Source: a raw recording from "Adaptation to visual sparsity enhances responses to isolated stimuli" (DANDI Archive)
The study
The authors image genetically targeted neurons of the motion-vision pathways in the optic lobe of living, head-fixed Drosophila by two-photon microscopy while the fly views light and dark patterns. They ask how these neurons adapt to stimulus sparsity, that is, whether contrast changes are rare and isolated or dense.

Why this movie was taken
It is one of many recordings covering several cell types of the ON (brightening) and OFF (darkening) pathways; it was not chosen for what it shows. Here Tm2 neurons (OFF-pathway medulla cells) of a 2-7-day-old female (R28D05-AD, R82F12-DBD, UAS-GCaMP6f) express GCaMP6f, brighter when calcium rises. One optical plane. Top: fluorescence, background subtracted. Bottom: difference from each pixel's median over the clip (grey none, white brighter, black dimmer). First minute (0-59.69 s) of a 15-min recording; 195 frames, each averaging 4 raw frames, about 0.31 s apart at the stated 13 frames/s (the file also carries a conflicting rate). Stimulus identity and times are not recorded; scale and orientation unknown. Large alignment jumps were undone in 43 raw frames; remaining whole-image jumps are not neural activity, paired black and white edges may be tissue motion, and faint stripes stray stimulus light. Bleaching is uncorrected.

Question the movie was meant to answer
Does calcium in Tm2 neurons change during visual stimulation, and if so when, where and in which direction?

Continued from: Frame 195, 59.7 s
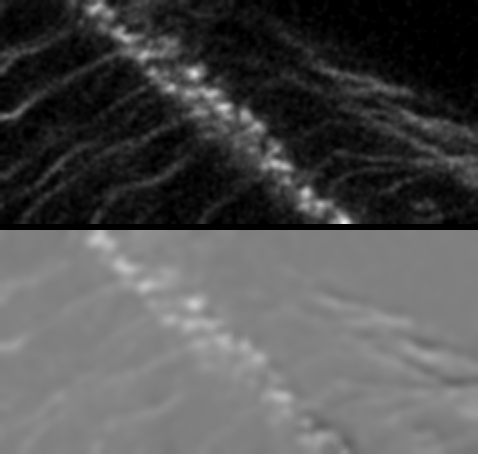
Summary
Tm2 neurons are OFF cells repeated across medulla columns. From other work, L2 is a main input to them (PMC4496578), dark bars raise and bright bars lower their calcium (PMC8371135), and their lobula output helps T5 compute motion direction. GCaMP6f reports a slowed version of their calcium.

Here arbour calcium rose widely in the first second, stayed high until 4.0 s and fell abruptly by 4.3 s. From about 5 to 17.5 s much of the layer probably rose and fell every 2 s; then it grew quiet. Four strong sweeps followed, each crossing the layer in about 1 s: from the far end to the converging-fibre end at 28.0-28.9 s, the opposite way at 38.8-39.7 s and 47.1-48.0 s, and again from the far end at 56.3-57.2 s. Before each sweep calcium fell 30-50% below median. One rounded arbour flared almost alone at 42.8 s, and the converging-fibre end flared separately at 56.0 s. The layer finished mildly above its clip median.

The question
Yes for change; the visual cause is probable but not shown. Tm2 calcium rises to two to three times its median in the arbours and falls back, sometimes below median. The best evidence is the 28.0-31.1 and 56.3-58.5 s sweeps, where recognisable arbours brighten in turn and dim in place; 38.8-40.9 and 47.1-48.0 s agree, with some frames blurred by movement (39.1, 39.4, 47.1, 47.4 s). Parallel neurites rise by 60-95% in the same order as their columns, the converging fibres less.

This movie alone has no stimulus times. In two other Tm2 flies of the study, however, brief surges recur at nearly the same times in both, several running along the layer in alternating directions, which spontaneous activity or movement would not do. By analogy the sweeps here are probably visual responses. I still cannot link rises to darkening: surges in an ON-cell (Mi1) recording come at similar times to those two flies. Nor can I judge adaptation to sparsity.

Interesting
1. Sweeps run both ways at the same speed. Dark edges or bars moving in opposite directions over neighbouring columns' views could do this. Confidence is high for the order and moderate for the cause. Test: map each column's receptive field, align to stimulus times, and add a calcium-insensitive red marker.

2. A 2 s rhythm is shared by far and middle arbours and parallel neurites between 5 and 17.5 s, but not by image displacement, and is absent afterwards. A flickering wide field could drive it. Confidence is moderate for the rhythm, low for the cause, since a rhythmic depth movement is not excluded. Test: compare with stimulus and behaviour logs, and with uniform-grey controls.

3. A fall in calcium precedes each sweep, and at 28.0-28.3 s the lowest columns lie just ahead of the front. A bright phase lowering Tm2 calcium, or an antagonistic surround, could explain it. Confidence is moderate for the fall, low for its cause. Test: present dark and bright edges separately, and image voltage.

